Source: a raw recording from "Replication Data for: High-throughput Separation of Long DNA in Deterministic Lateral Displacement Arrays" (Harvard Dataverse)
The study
The authors drive purified, dye-stained DNA by pressure through PDMS pillar arrays designed to sort by size (deterministic lateral displacement), and ask how DNA length, concentration and flow speed affect its sideways position. There are no cells or enzymes; motion is passive transport.

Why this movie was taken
It is one of many recordings at different pressures, at the inlet or outlet, one colour channel each. Here a mix of phage T4 DNA (166 kbp, 8 µg/mL) and phage lambda DNA (48.5 kbp, 24 µg/mL) in about 1x TE buffer is filmed at the inlet at 3000 mbar, the highest pressure used (mean gap speed about 34 mm/s). The sample is fed in along one side, beside DNA-free buffer; flow is inferred to run bottom to top. Grey is YOYO-1 on T4 DNA; lambda DNA was filmed separately. Pillars (pitch about 18 µm, gaps 2.8 µm, row shift 1/50) are unstained. Widefield, 10x, 1.6 µm/pixel, 148 consecutive frames 101.7 ms apart, 100 ms exposure, about 15 s. Moving DNA is motion-blurred, and apparent pattern motion may be aliased. When flow started is unknown.

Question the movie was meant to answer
How is the T4 DNA distributed across the array width at the inlet at this pressure, and does this vary over time?

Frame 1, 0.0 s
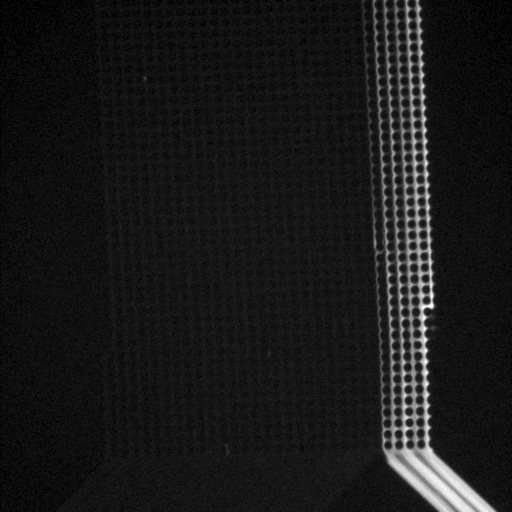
The system is a passive DNA sorter. Long T4 molecules, stained with YOYO-1, are mixed with unlabelled-in-this-channel lambda DNA and pushed through a forest of pillars. At rest, T4 is a loose random coil, probably a few µm across and comparable to the 2.8 µm gaps. In this design, large objects are bumped along the tilted pillar columns while small ones zigzag with the flow. Coils are soft, however, and flow at tens of mm/s should stretch them far faster than they can relax. The mixture is also probably near the concentration where coils begin to overlap. The movie asks whether T4 still forms a steady stream under these conditions.

At this moment flow appears established. T4 arrives from the angled feed channel and fills only four or five pillar columns beside one wall, while the DNA-free buffer lanes stay almost dark. The stream's inner edge is dim and follows the leaning pillar columns, which fits bumping, though the whole pattern is tilted and laminar flow could look similar. The band is smooth along its length, with no visible waves. DNA should cross the field within one exposure, so this is a time average. Signal is brightest at a step in the side wall, perhaps where DNA lingers.

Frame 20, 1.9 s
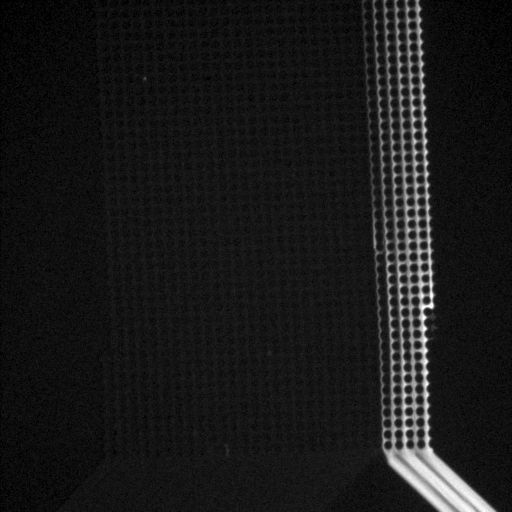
The T4 stream holds its shape: over 1.9 s its width and its boundary with the DNA-free buffer do not visibly change, and its total signal rises only by a few percent. At the stated gap speed, the DNA in view should have been replaced tens of times, so this is a maintained flow pattern rather than the same molecules sitting still. T4 shows no sign of spreading into the buffer lanes.

Along the inner edge, the dim outermost lane has a persistent kink, with a brighter stretch just downstream. That stretch strengthens by roughly a fifth during this interval, while the same lane upstream of the kink stays level. DNA caught on a pillar could collect more DNA in this way; a local pillar defect would explain the fixed place but not the gain. The bright wall step is too bright for the recording's scale, so slow build-up of DNA there could go unseen.

Regular waves of DNA are known from other pillar arrays at about four times the overlap concentration (PMC10893274), denser than this sample should be. None is visible here, but fluctuations faster than the exposure would be averaged away.

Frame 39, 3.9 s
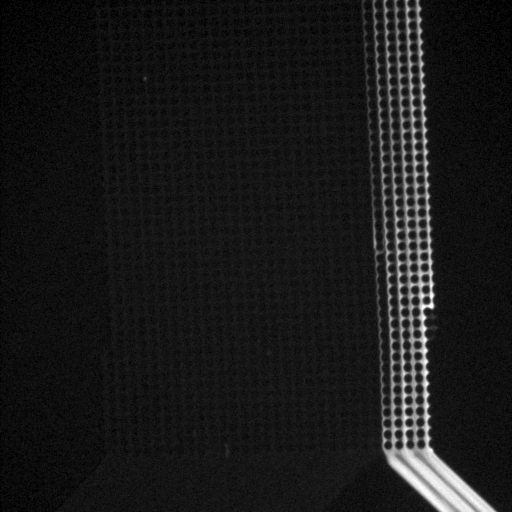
The T4 stream keeps its place, but DNA held at the kink appears to be lost during this interval. At about 2.5 s, between one exposure and the next, the brighter stretch past the kink loses over a third of its signal, then regains most of it by 3.8 s. Neither the same lane upstream nor the neighbouring lane drops with it, so DNA supply did not fail. Several T4 molecules snagged at one pillar could detach together and be replaced by new captures; a fixed pillar defect that merely diverts fluid would not switch so suddenly. The stream's width and border with the buffer do not change, and its total signal has crept up by about 5% since the start.

The sharp border with the buffer is expected from the speed alone. From lambda's free diffusion of about 0.5 µm²/s, I estimate roughly 0.2–0.3 µm²/s for the longer T4, which crosses the field in tens of milliseconds. Diffusion would move it only a fraction of a µm sideways, far less than one pillar pitch. The feed channel's persistent dark streaks, already present before the first pillar row, agree with such unmixed laminar flow; an upstream obstacle probably creates them. A sharp edge therefore does not by itself show that pillars are bumping T4. Displacement relative to the flow would be the real test.

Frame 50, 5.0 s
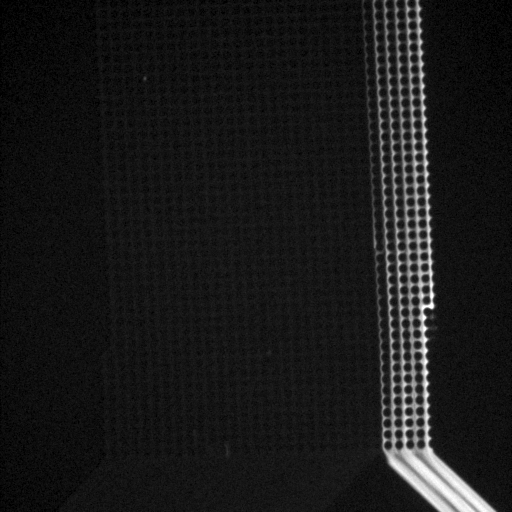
The T4 stream is still in steady flow. From 3.9 to 5.0 s its width, its border with the buffer and its profile across the lanes do not change. The brighter stretch past the kink only flickers, so nothing shows a net gain or loss of DNA there.

This steadiness does not mean the coils are undisturbed. A molecule would pass from one pillar row to the next in about half a millisecond at the gap speed, or roughly 1.5 ms allowing for the wider, slower spaces between gaps. T4 in dilute solution takes on the order of a second to recoil. Stretched molecules should therefore have no time to relax between rows, although single shapes cannot be seen here.

In the buffer lanes, a faint streak about one pitch long stays fixed at the array entrance, aligned with the flow. It could be a snagged T4 molecule pulled out downstream, since T4's full length is over 50 µm. But an object in the same place also appears in companion recordings through the lambda-dye filter, at this pressure and at 200 mbar. That favours a long-lived mixed DNA tangle or fluorescent debris over one newly caught T4 molecule.

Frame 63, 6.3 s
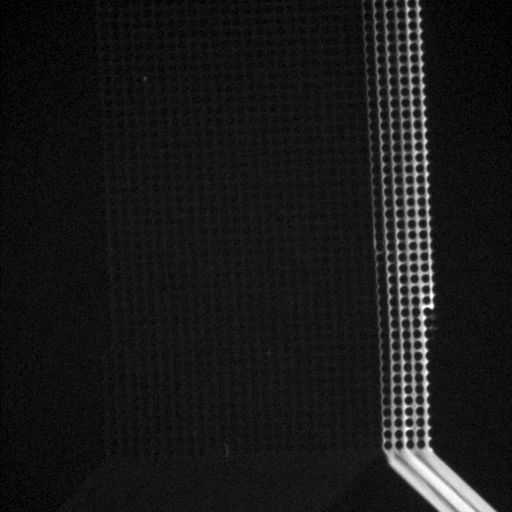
The T4 stream keeps its width and its border with the buffer from 5.0 to 6.3 s, but the stretch past the kink weakens again. At about 5.3 s it drops within one exposure and then stays roughly a fifth lower on average for the next second, which fits another partial loss of DNA held there. The outermost lane as a whole flickers less.

Inside the stream, small groups of neighbouring gaps brighten and fade from one exposure to the next. Ordinary supply variation would pass through the whole field within about one exposure and brighten all rows alike, so changes confined to a few rows suggest DNA briefly gathering and leaving locally. No regular travelling wave or sideways shift is seen.

Inertia is unlikely to disturb this flow: at the stated speed and gap size the Reynolds number is only about 0.1. Elasticity is the likelier source of instability, because the shear in a gap, roughly 10⁴ per second, greatly outpaces T4's relaxation. Stretched, overlapping coils could then store enough tension to push fluid sideways. If that happens here, it does not move the averaged stream.

The streak in the buffer lanes stays at the array entrance, so whatever it is remains firmly held against the flow.

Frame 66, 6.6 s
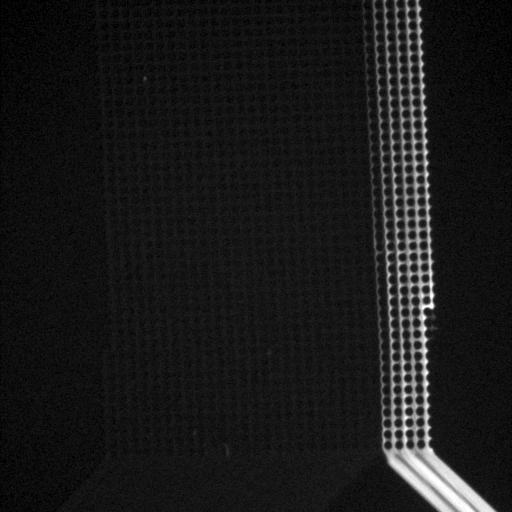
T4 continues to flow as a steady stream over these 0.3 s, with no change in its width, its course along the tilted columns or its profile across the inner lanes. The one possible difference is at the border with the buffer. The dim outermost lane, including the brighter stretch just past the kink, looks slightly weaker in the last frame. A single frame barely beyond the usual flicker does not establish a release of trapped DNA.

That lane is where a small disturbance should show first. It carries only the fringe of the sample, so a slight shift in the balance between sample and buffer flow, or in the path of coils along the edge, would change its DNA content by a large fraction while leaving the full lanes almost untouched. If the dimming lasts, less T4 is reaching the edge; if it reverses, it was ordinary supply noise. The kink itself remains in place.

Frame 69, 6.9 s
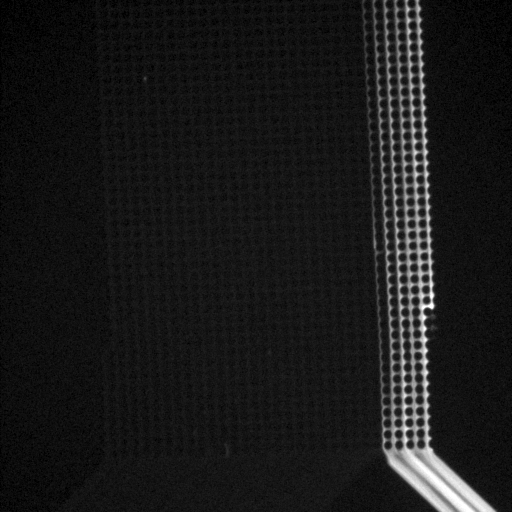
The T4 stream stays in steady flow, and the dimming at its border with the buffer did not last. The outermost lane, including the stretch just past the kink, is back to its usual strength within a frame or two and remains so at 6.9 s. This argues against a lasting loss of DNA from the edge or a sustained shift in the sample–buffer balance; ordinary variation in supply, or camera noise in such a weak lane, is enough to explain it.

At the stated speed the fluid renews the field within one exposure, so a brief dip in DNA supply could clear that quickly. Brief detachment and recapture of DNA at the kink cannot be excluded, but nothing here requires it. The kink stays at the same pillar, which favours a fixed local obstruction over a travelling disturbance. The inner lanes keep their profile, with no resolved wave, and the streak at the array entrance is still held.

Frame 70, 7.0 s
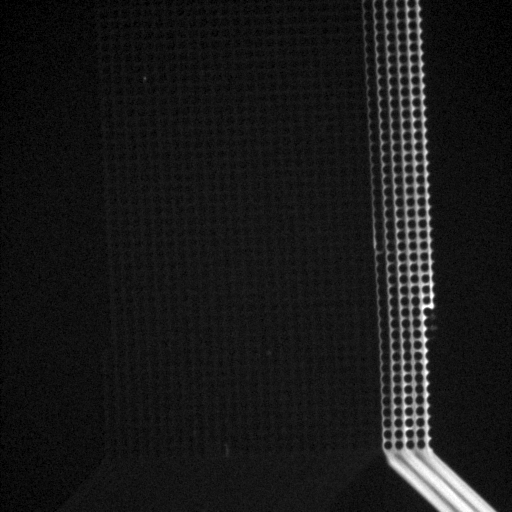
The T4 stream is still in steady flow over this single 0.1 s step. Its width, its border with the buffer and its profile across the lanes hold, and the outermost lane keeps the strength it regained. The stretch past the kink is brighter for this exposure, as it has been before, with the kink still at the same pillar.

Upstream, the dark streaks in the feed channel keep their positions and vary only slightly in contrast, while one gap a few rows into the array looks a little brighter. Uneven DNA delivery, or a clump of entangled T4 pausing at a pillar, could do this, but one frame does not separate either from the usual flicker.

At the stated speed, altered supply should have reached most or all of the visible array within this exposure. A change confined to one gap is therefore more easily explained by something local than by a change in the feed.

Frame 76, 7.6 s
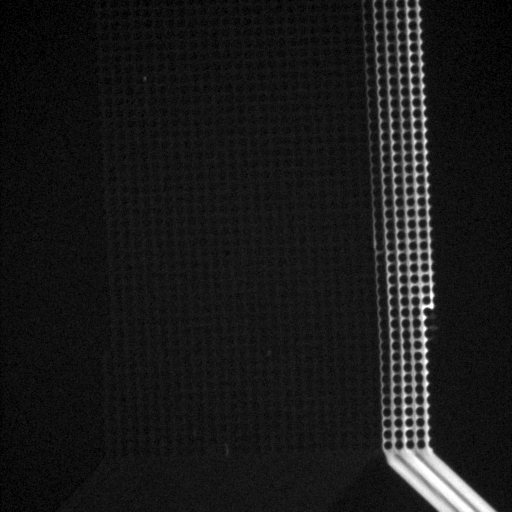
The T4 stream stays in the same steady flow over these 0.6 s, with no lasting change in its width, its border with the buffer or its lane profile. The brighter gap a few rows into the array did not last, so a lasting snagged clump there is unlikely; brief local gathering of DNA or noise is enough. The stretch past the kink fades and recovers from frame to frame, while the kink itself stays put.

The bright step at the side wall may have a structural cause. Above it, one more pillar column appears beside the wall, probably because the design fills the space left as the tilted columns lean away from it. T4 occupies this new lane immediately, so the wall-side fluid there comes from the DNA stream rather than the buffer. A slow-flow corner would also let DNA linger. Because the step exceeds the recording's brightness scale, this movie cannot show whether a deposit there is growing.

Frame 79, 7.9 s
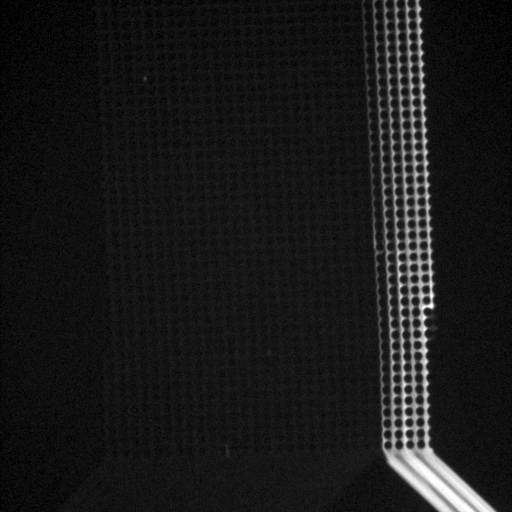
The T4 stream stays in place over these 0.3 s, with its width, its border with the buffer and the kink unchanged. The less saturated surroundings of the bright step look slightly weaker in the last frame, but this is within the usual flicker and does not show that DNA held there has left.

Across the inner lanes, the signal runs as bright lines past the pillars, with a weaker signal in the sheltered spaces between one pillar and the next. T4 therefore probably occupies those spaces as well as the fast channels, although blur from neighbouring lanes adds to the signal there. The sheltered signal is not constant: it varies by about a tenth or more between exposures, proportionally more than the lanes do, and neighbouring spaces along a column tend to change together.

Fluid between closely spaced pillars is generally slow, so a coil that enters could stay longer than its neighbours and partly recoil. In square arrays at higher DNA concentration, DNA repeatedly builds up in vortices in these spaces and is then shed (PMC10893274). Weak, short-lived gathering of that kind could occur here, but vortices are not resolved and simple exchange of uneven DNA is also possible.

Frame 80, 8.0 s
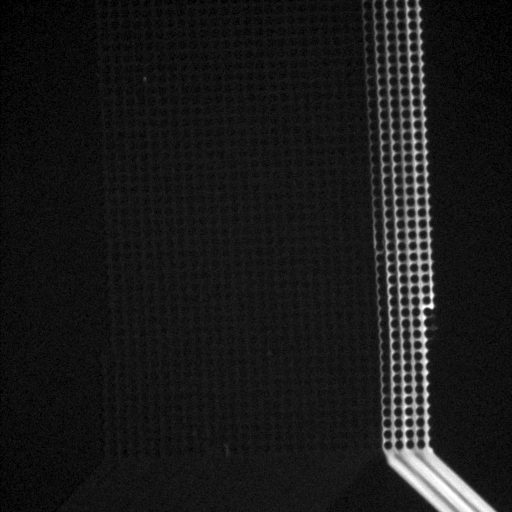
The T4 stream remains in steady flow over this 0.1 s step. Its width, lane profile and border with the buffer do not change beyond flicker, and the kink and the streak at the array entrance stay fixed.

This constancy allows a test of displacement, which I earlier left open because of the pattern's tilt. The channel is tilted too, but roughly half as much as the pillar columns, which fits the designed 1/50 row shift. The stream's inner edge follows the columns, so T4 there moves nearly one lane away from the channel axis over about 40 rows. Bumping would do this, and stretched or crowded coils could still be bumped. It is not proof: the stream also fills the added wall-side lane, so it widens rather than leaving the wall, and the stepped wall could divert fluid locally. A tracer too small to be bumped would separate these explanations.

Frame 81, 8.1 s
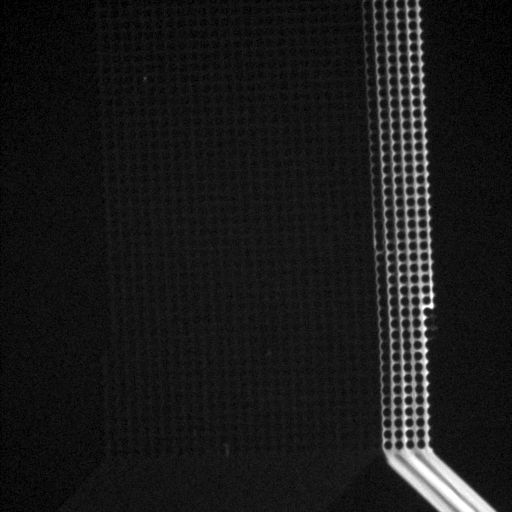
The T4 stream keeps its width and its border with the buffer over this 0.1 s step, and the kink and the streak at the array entrance stay at their pillars. Inside the stream, however, DNA is briefly redistributed. From one pillar about two-thirds of the way up the field, an inner lane becomes 15–20% brighter along all the rows downstream, while the same lane upstream does not. A change in the feed would have brightened the rows upstream too, so DNA was probably released or diverted at that pillar: a clump of entangled T4 shedding a trail would fit, as would a passing local swirl. The feed channel's streaks stay in place.

The visible T4 is only a quarter of the DNA mass in the sample; the rest is lambda DNA, not seen in this channel. Using typical coil sizes, I estimate that 8 µg/mL T4 and 24 µg/mL lambda would each fall somewhat below their own overlap concentration, but together they roughly reach it. T4 coils therefore probably move among lambda coils that press on and may entangle with them. If crowding shapes T4's path, unseen lambda contributes to it, and this movie alone cannot separate its influence from that of T4 itself.

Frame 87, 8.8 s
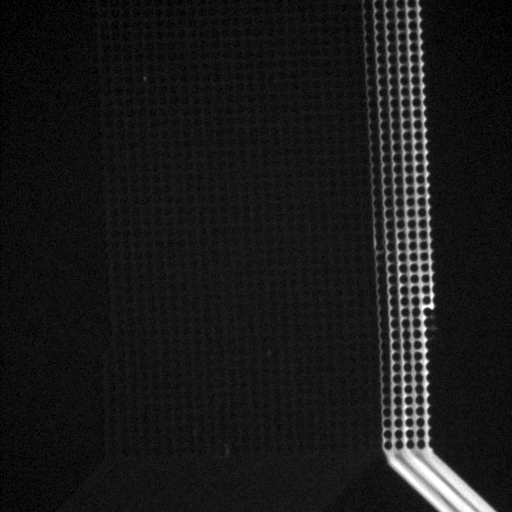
The T4 stream holds its width and its kinked inner border over these 0.7 s, but DNA continues to gather and clear locally within it. The trail along an inner lane at 8.1 s is gone in the next exposure, and the outermost lane downstream of the kink is then about 10–15% brighter for one exposure. At 8.3 s a single sheltered space deep in the stream brightens strongly and is normal again 0.1 s later. Each disturbance lasts about one exposure and leaves the stream's edge where it was. Brief trapping of DNA tangles, or weak elastic swirling between pillars, would explain this better than uneven feeding, because only some rows are affected.

The feed channel's dark streaks vary a little in contrast but keep their positions and spacing, as expected for the wake of a fixed upstream obstacle.

YOYO-1 reports the amount of stained DNA, not its length. Strong stretching in narrow gaps can break long DNA, and T4 is more vulnerable than lambda, but fragments carrying the same total dye would keep the averaged signal constant. Steady brightness is therefore no evidence that T4 remains intact; measuring lengths at the outlet would be. Nor does it rule out dye damage, since the flowing molecules are continually replaced by fresh ones.

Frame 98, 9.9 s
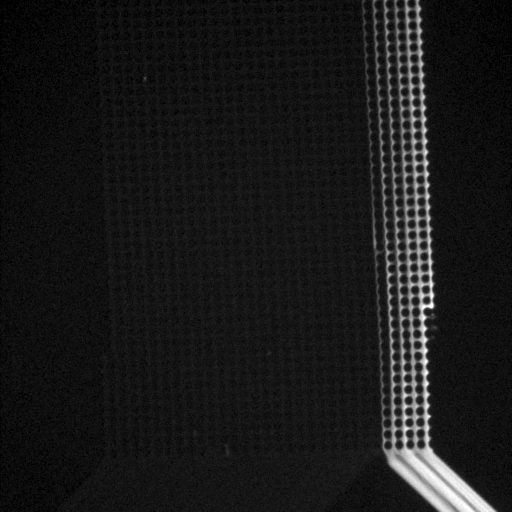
The T4 stream loses part of its edge in this interval. At about 9.7 s the outermost lane, steady until then, falls by about a fifth within roughly half a second along its whole length. The fall is already present at the corner where the feed channel meets the first pillar row, so it arises at or before the array entrance, not from T4 gradually leaving its pillar columns. Background in the buffer lanes does not change, so the lamp did not dim. A slight shift in the balance between sample and buffer flow would do this, as would DNA or debris lodging at the entrance corner. The stretch past the kink dims much less than the lane that feeds it, which fits DNA held there.

The streak at the array entrance remains, as does a second, fainter speck near it that keeps its place throughout.

The buffer side is not completely dark: its feed channel and lanes are slightly brighter than the solid PDMS, so the pillars there show faintly. Scattered light from the stream, background from the buffer itself or traces of dye or DNA could cause this. T4 escaping across the border is a poor explanation, because the weak signal is already present in the buffer feed upstream of the pillars and does not visibly grow downstream. Any T4 leakage into the buffer lanes is therefore below what this recording can detect.

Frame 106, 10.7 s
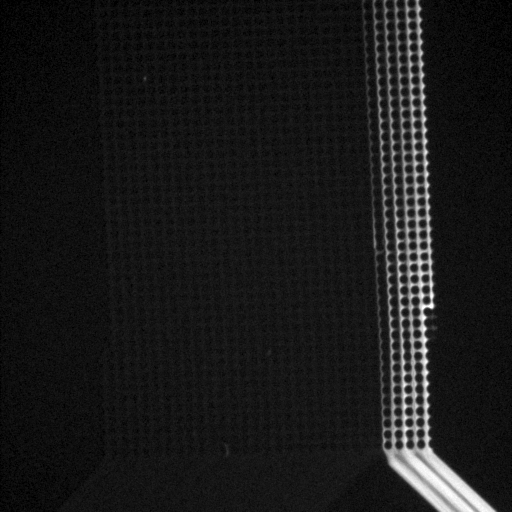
The T4 stream keeps its new, weaker edge: from 9.9 to 10.7 s the outermost lane stays about a fifth below its earlier strength, so the loss at 9.7 s was not flicker. The stream's total signal hardly changes and a lane nearer the wall is slightly stronger than before, which points to DNA being redistributed toward the wall rather than a smaller supply. At the entrance, the streak and the fainter speck beside it are still held.

The kink offers one more clue. A weak cross-link of T4 signal joins the dim outermost lane to its fuller neighbour there, and the brighter stretch begins at that point and fades over roughly five rows downstream. A misshapen gap could divert T4-rich fluid sideways, but diverted T4 would be expected to stay bright farther downstream. DNA caught at the pillar and trailing with the flow would fade more naturally, although five rows is about 90 µm, longer than one T4 molecule, so it would probably need several. A companion lambda recording at 200 mbar supports this: there a very bright object of the same bent outline sits at this pillar although the lane around it is almost free of DNA. The stretch also keeps its brightness now that the lane feeding it has weakened. Stopping the flow would test this, since tethered DNA would recoil in place.

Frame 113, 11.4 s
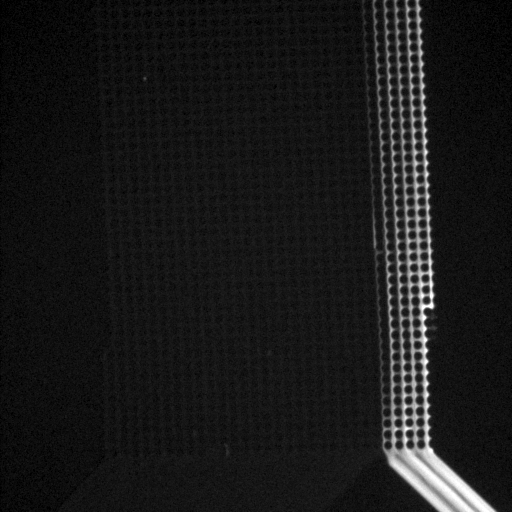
The edge of the T4 stream weakens further over these 0.7 s. The outermost lane falls from about three-quarters to about 70% of its strength before 9.7 s, while a lane nearer the wall gains nearly a tenth. The stream's total signal is unchanged, so the sample is being squeezed slightly toward the wall, or its entry path is altered, rather than running out. In the feed channel the side nearer the outer wall has also been growing brighter, so part of this change is already present before the pillars. The stretch past the kink brightens and weakens without a trend.

Besides the streak and the fainter speck at the entrance, the buffer lanes hold another speck far downstream, fixed throughout the interval. Free DNA would cross many rows within one exposure, so this is something caught, either stained DNA or debris. Small differences in its outline between 10.7 and 11.4 s are within noise. A spark between these objects for a single frame at 11.3 s is sharper than any held object and is most likely a camera event, not a capture. None of this indicates T4 spreading from the stream.

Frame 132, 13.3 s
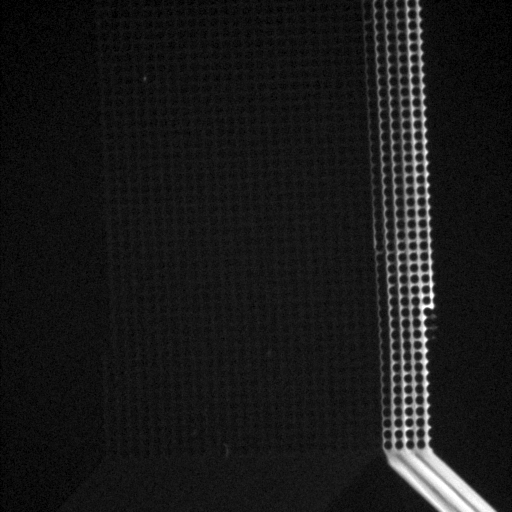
The T4 stream's edge reaches its weakest state in this interval. At about 12–12.5 s the outermost lane carries only about three-fifths to two-thirds of its strength before 9.7 s, while a lane nearer the wall is up by roughly a tenth and the total signal holds. The stream's width in lanes does not change; DNA is shared differently among them. The stretch past the kink keeps its place, brightening and weakening without a lasting change. The streak and specks in the buffer lanes remain held, though none is proven to be DNA.

Just upstream of the bright wall step, faint spots lie outside the stream's wall edge, spaced one pillar row apart. They grow stronger by roughly a fifth between about 11.4 and 12 s and stay raised into the next second. The adjoining wall-side lane rises by only a few percent, and the dark wall just up- and downstream of the spots does not brighten, so scattered light is a poor explanation. More probably, some T4 enters small, poorly flushed recesses between pillars set into the wall, where exchange with the stream is slow.

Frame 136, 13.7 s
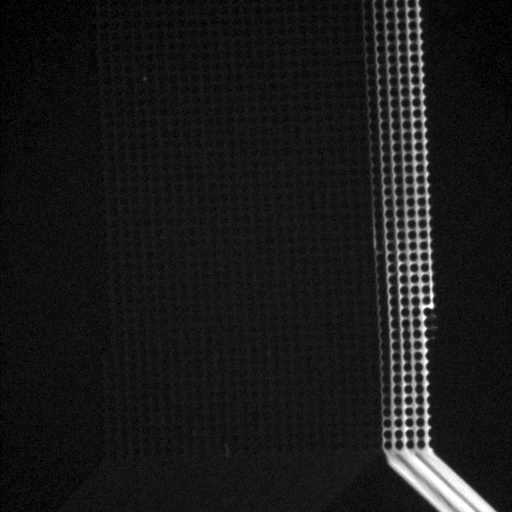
The T4 stream's edge remains weak over these 0.4 s: the outermost lane is still only about two-thirds of its strength before 9.7 s, with the extra DNA in lanes nearer the wall. The border with the buffer lies where it did, the kink stays at the same pillar, and the brighter stretch past it shows no lasting gain or loss of DNA.

The persistence of this state bears on its cause. T4 recoils in about a second when dilute, probably somewhat more slowly among crowded coils, so the weak edge has now lasted several relaxation times. A passing elastic disturbance of single coils should have faded; a lasting shift in the sample–buffer balance, or something lodged at the entrance corner, fits better. A slow rearrangement driven by stored tension in crowded DNA is harder to exclude. Either way, nothing shows the change repeating as a wave.

The streak at the array entrance keeps its slightly bent outline, and small differences between frames are near the noise limit, as are those in the far-downstream speck.

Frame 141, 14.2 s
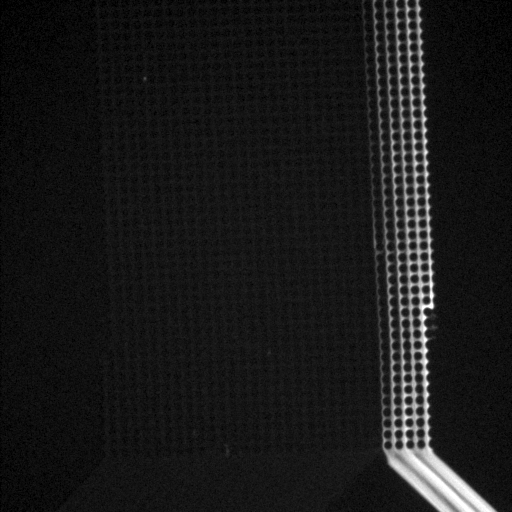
The T4 stream's edge stays weak over these 0.5 s. The outermost lane remains near two-thirds of its strength before 9.7 s, with no change in the stream's width, and the stretch past the kink fades and recovers within its usual flicker.

In the buffer lanes the streak at the entrance, the fainter speck beside it, another faint speck deeper in the lanes and the far-downstream speck all keep their places and their brightness. They lie many lanes from the stream, farther than diffusion could carry T4 during its transit. Companion recordings at other pressures show the streak and specks in the same places, so they were probably caught in an earlier run or during loading. They could be stained DNA or fluorescent debris. Either way, they say little about present sideways transport of T4.

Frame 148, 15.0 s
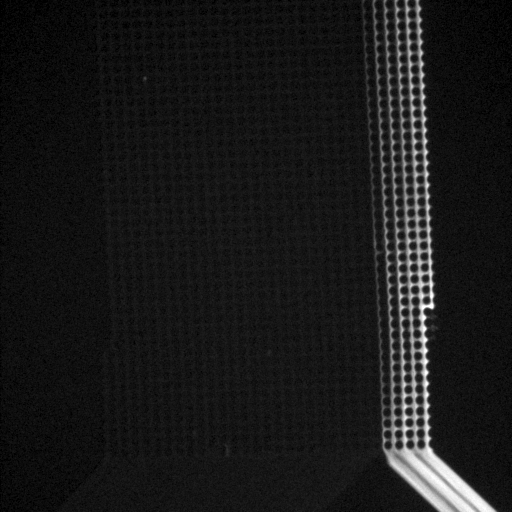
T4 ends the recording in the same wall-side stream, with its border with the buffer in place but its edge lane still weaker than at the start. The outermost lane has partly recovered, to about three-quarters of its strength before 9.7 s, and a lane nearer the wall is still up by roughly a tenth. The stretch past the kink moves the opposite way: from 14.6 s it weakens by over a quarter and stays low for the last few frames, while the lane feeding it strengthens. That fits loss of DNA held at the kink, though the recording stops before it could show a recovery. The entrance streak and the specks in the buffer lanes stay held.

At this pressure, then, T4 occupies a narrow wall-side stream at the inlet, a few full lanes plus a dim fringe. Its position and width do not vary over 15 s, but its distribution among the lanes does, mainly through one lasting loss from the fringe. Whether faster waves exist within it, and whether bumping or the flow itself sets the stream's tilt, needs shorter exposures and a small tracer.

